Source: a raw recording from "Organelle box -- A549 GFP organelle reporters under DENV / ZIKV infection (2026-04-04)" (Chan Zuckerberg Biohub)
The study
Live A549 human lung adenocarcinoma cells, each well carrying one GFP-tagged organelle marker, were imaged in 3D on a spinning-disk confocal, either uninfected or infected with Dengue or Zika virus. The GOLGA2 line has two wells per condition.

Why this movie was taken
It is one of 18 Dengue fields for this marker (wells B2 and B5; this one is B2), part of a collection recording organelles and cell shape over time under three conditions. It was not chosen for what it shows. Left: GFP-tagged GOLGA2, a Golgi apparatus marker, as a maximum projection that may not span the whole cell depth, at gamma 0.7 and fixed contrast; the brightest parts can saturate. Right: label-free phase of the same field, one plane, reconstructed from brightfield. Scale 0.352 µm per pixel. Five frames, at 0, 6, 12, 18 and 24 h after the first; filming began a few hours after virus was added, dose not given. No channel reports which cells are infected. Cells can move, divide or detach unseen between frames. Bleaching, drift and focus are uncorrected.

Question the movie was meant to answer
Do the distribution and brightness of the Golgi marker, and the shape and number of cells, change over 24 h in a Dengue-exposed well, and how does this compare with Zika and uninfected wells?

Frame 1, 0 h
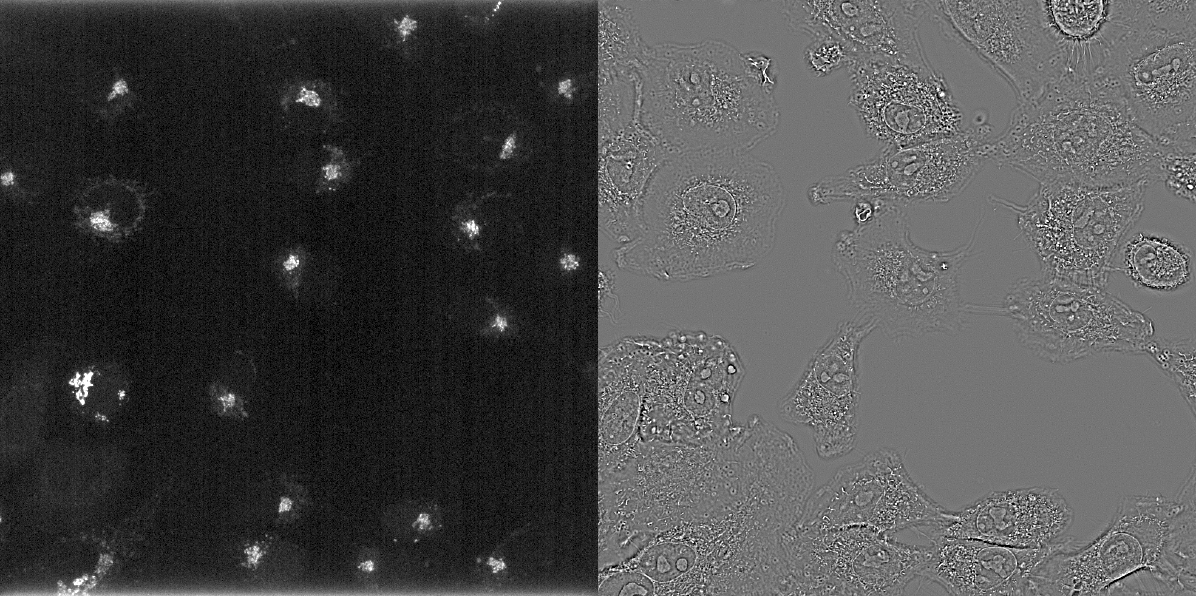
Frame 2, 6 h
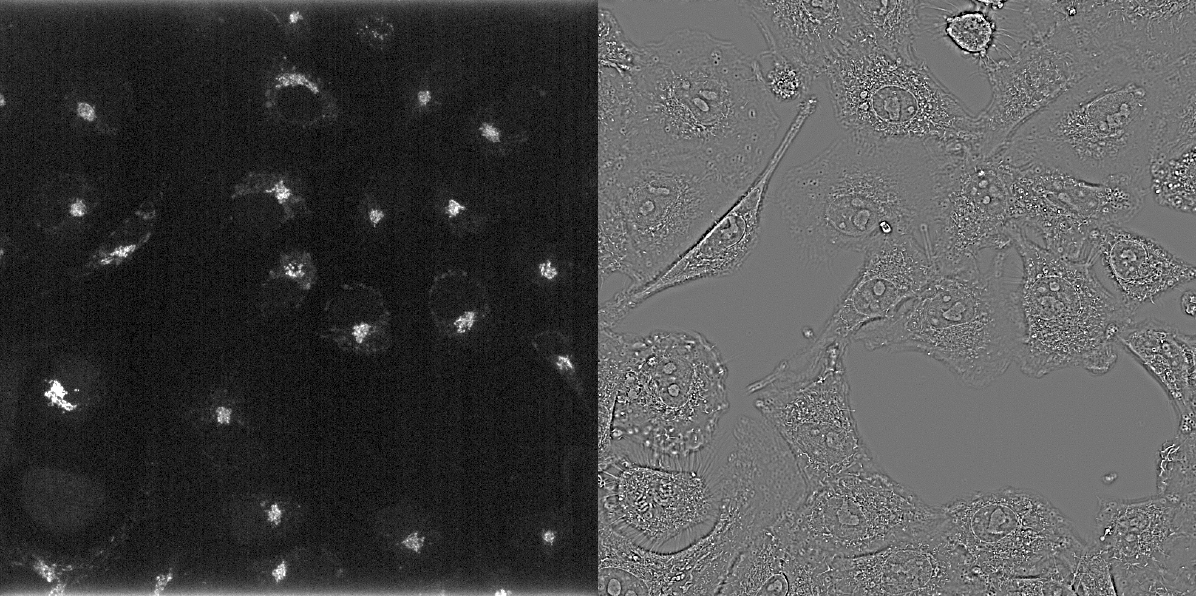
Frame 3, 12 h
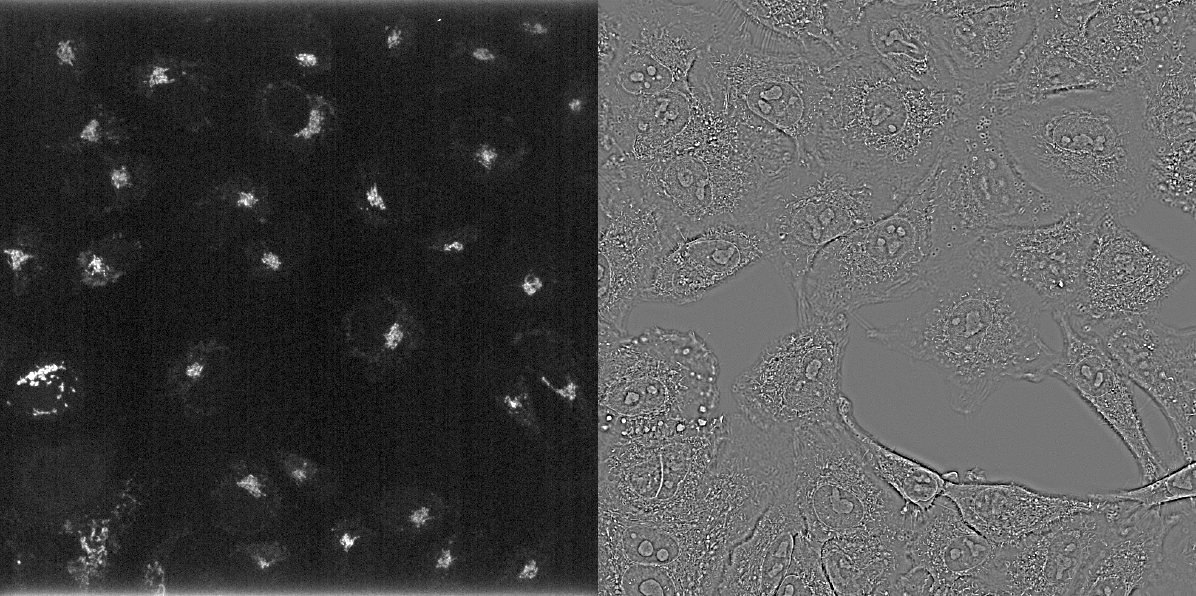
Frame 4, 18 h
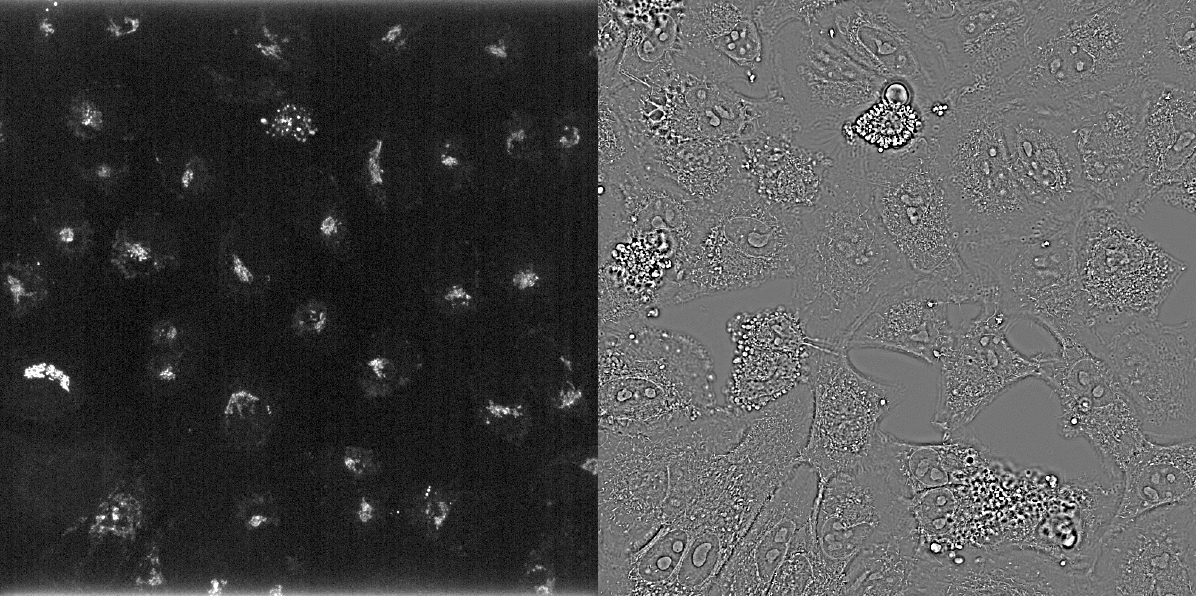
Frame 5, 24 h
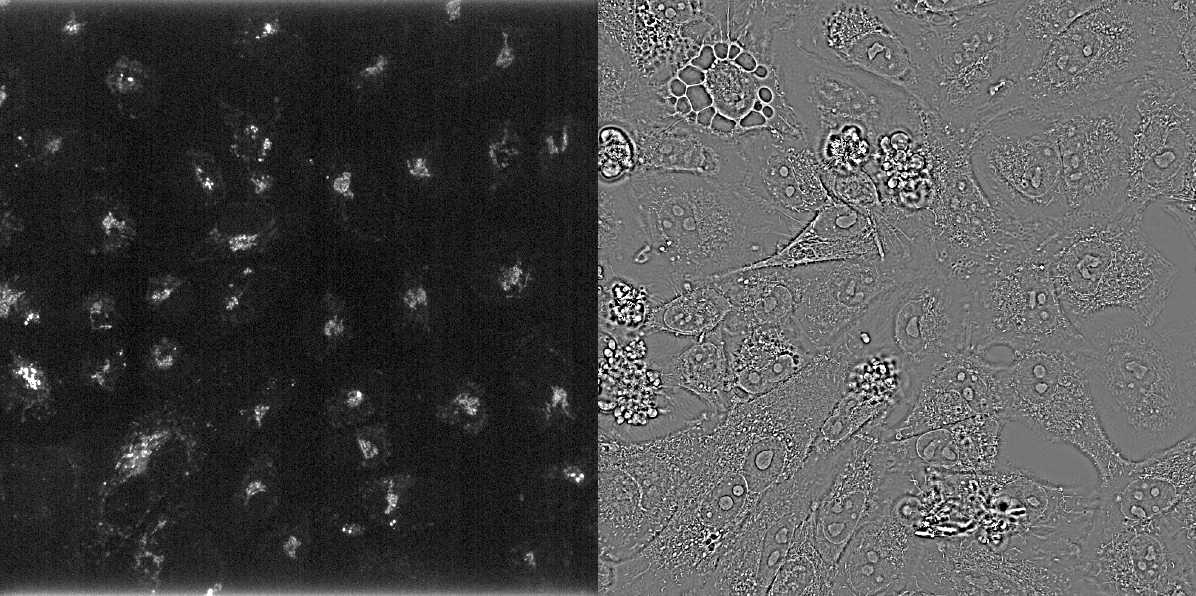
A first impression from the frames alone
GOLGA2 sits in a central island inside a ring of large vacuoles and does not line them. Seen: at 24 h about a dozen large clear vacuoles pack the cytoplasm around one nucleus. The marker is a dim loose patch with one very bright round dot, over or against the nucleus, and no GOLGA2 rim follows the large vacuoles. At 18 h a cell nearby has coarse vacuoles on one side only. Inference: the vacuoles are not simply swollen cis-Golgi. Late endosomes, macropinosomes or ER remain candidates, and the Golgi seems to be pushed inward and reduced to a dim mass plus a dense body. Known: massive ER-derived vacuolation has been reported in some Zika-infected cells; infection of this cell is not shown. It is only one cell, and a thin or weak rim could be missed at this contrast.

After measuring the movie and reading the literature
Golgi marker does not coat large cell vacuoles
In a Dengue-exposed well one cell filled with large clear bubbles that carry no visible coat of its Golgi marker, and milder bubble-filled cells appear in other virus-exposed fields but not in two fields of one uninfected well; infection of these cells was not tested.

What could not be tested comes first: no channel shows infection, no marker identifies the vacuoles, the z-stack was not available, and only one uninfected well was viewed. An automatic count failed to separate conditions.

At 24 h one cell in this Dengue-exposed field has a periphery packed with large, smooth, phase-lucent vacuoles around an island holding the nucleus, granular cytoplasm and the Golgi. The first reader's main point stands for this cell: GOLGA2 does not outline the outer vacuoles. Linearised GFP on rims equals that in lumens (42.9 versus 42.8), while the Golgi patch reads 155; a rim of about 3-4% of the Golgi's mean excess should have shown. Faces touching the island could not be scored.

Two details need correcting. The Golgi is not reduced: its integrated signal is above the field median. It is looser, with two or three bright bodies. And vacuolated cells are not unique to this one, though its full ring is. By eye there are ten milder examples: five in another field of the same well, four in the second Dengue well, one in a Zika field. Seven of the ten have a compact Golgi patch beside the nucleus; the other three are loose, split or overlapped by a neighbour. Of seven usable measured cells, three show no rim excess and four a slight one (+4 to +7, three at about 3 SE), under 2% of the Golgi peak excess. Cytoplasm between vacuoles or spill could explain it, but a trace of GOLGA2 cannot be excluded there. No usable cell has a Golgi-level rim (8 of 8 with the main cell).

Two fields of the one uninfected well, viewed at all five times, show no frank case; one has a granular, vesicle-rich cell. No such cells were seen at 0-12 h in the movies viewed. The 18 h cell is a plausible, untracked precursor.

The best reading is a late vacuolation of a compartment without Golgi-level GOLGA2. Seen: the vacuoles, the lack of a Golgi-level rim, the recurrence. Inferred: that virus causes it and that the Golgi is displaced inward. ER dilation and endolysosomal or macropinocytic swelling both fit; the sibling NCLN and LAMP1 lines could decide. The maximum projection could miss a rim outside its depth.

Massive ER-derived vacuolation is known for Zika (PMC6971992; PMC7508361), and Dengue exposure vacuolates monocytes (PMC8121593). The primary Zika paper could not be opened. What remains new is small: a descriptive case in Dengue-exposed A549 wells with a Golgi marker that, as expected for ER or endosomal vacuoles, does not coat them.

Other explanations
(1) Swollen cis-Golgi: under 5% for the main cell; no rim GFP, Golgi total not lost. A Golgi membrane stripped of GOLGA2, a peripheral protein, cannot be excluded. (2) Weak GOLGA2 or a shared trace on rims: about 10-15%; 4 of 7 other cells are slightly positive, which could equally be cytoplasm between vacuoles or spill from nearby Golgi. (3) Swollen endosomes, lysosomes or macropinosomes: about 40%; for: smooth lucent packed vacuoles, and A549 cells make macropinocytic vacuoles under a drug (PMC9267113); against: no direct evidence here. (4) ER dilation, paraptosis-like: about 50%; for: reported with Zika (PMC6971992; PMC7508361); against: no ER marker, Dengue is not Zika. (5) Vacuolation unrelated to virus (crowding, phototoxicity, medium, well effects): about 35%; for: one uninfected well tested; against: no comparable cell there in 2 of 2 fields. (6) Gaps or blebs outside the cell: about 5%; retraction fibres lie beyond the vacuoles. (7) Projection or display effect: GFP is a maximum projection that may not span the vacuole depth, phase is one plane, so a rim out of range could be missed (about 10%). A projection would add out-of-plane light rather than hide a rim within range. Gamma was inverted before measuring; saturation affects only the bright bodies and makes Golgi totals lower limits.

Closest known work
Nearest opened: PMC6971992 (review) summarising Monel et al. 2017: extensive ER-derived vacuoles and paraptosis-like death with Zika. Same: flavivirus, massive vacuoles. Differs: Zika; passages read give no Golgi marker. PMC5470047 (Monel et al.): tried, not in the open collection, so whether it tested a Golgi marker or Dengue is unknown to me. PMC7508361 (opened): Zika in human myoblasts, strong vacuolation by EM; no Golgi marker in passages read. PMC8121593 (opened): Dengue exposure vacuolates monocytes in whole blood; different cell type. PMC11496782 (opened): label-free JEV-infected Vero cells; dark perinuclear convoluted membranes, not large clear vacuoles. PMC9267113 (opened): drug-induced macropinocytic vacuoles in A549; no virus. PMC9555206 (abstract only): Zika vacuoles in neural progenitors. Left as new: only the descriptive combination of vacuolated cells in Dengue-exposed A549 wells with a live GOLGA2 marker that does not outline the vacuoles.

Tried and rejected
An automatic vacuole detector was rejected: it missed many large vacuoles and flagged cell edges and rounded or dying cells, scoring 22, 14 and 7 in Dengue, 8 in Zika and 10 and 1 in uninfected at 24 h, so it does not separate conditions; counts above are by eye and unblinded. Phase-correlation drift gave implausible, low-confidence shifts. The first rim script failed on array size and was rerun. A frame-3 integrated value at a guessed position missed the Golgi and was ignored. One of eight comparison cells was unusable (+25, one vacuole). Two further vacuolated DENV_7 cells were viewed but not measured, one overlapped by a bright neighbour. No artificial rim was injected, and the moved-mask null was run for the main cell only.

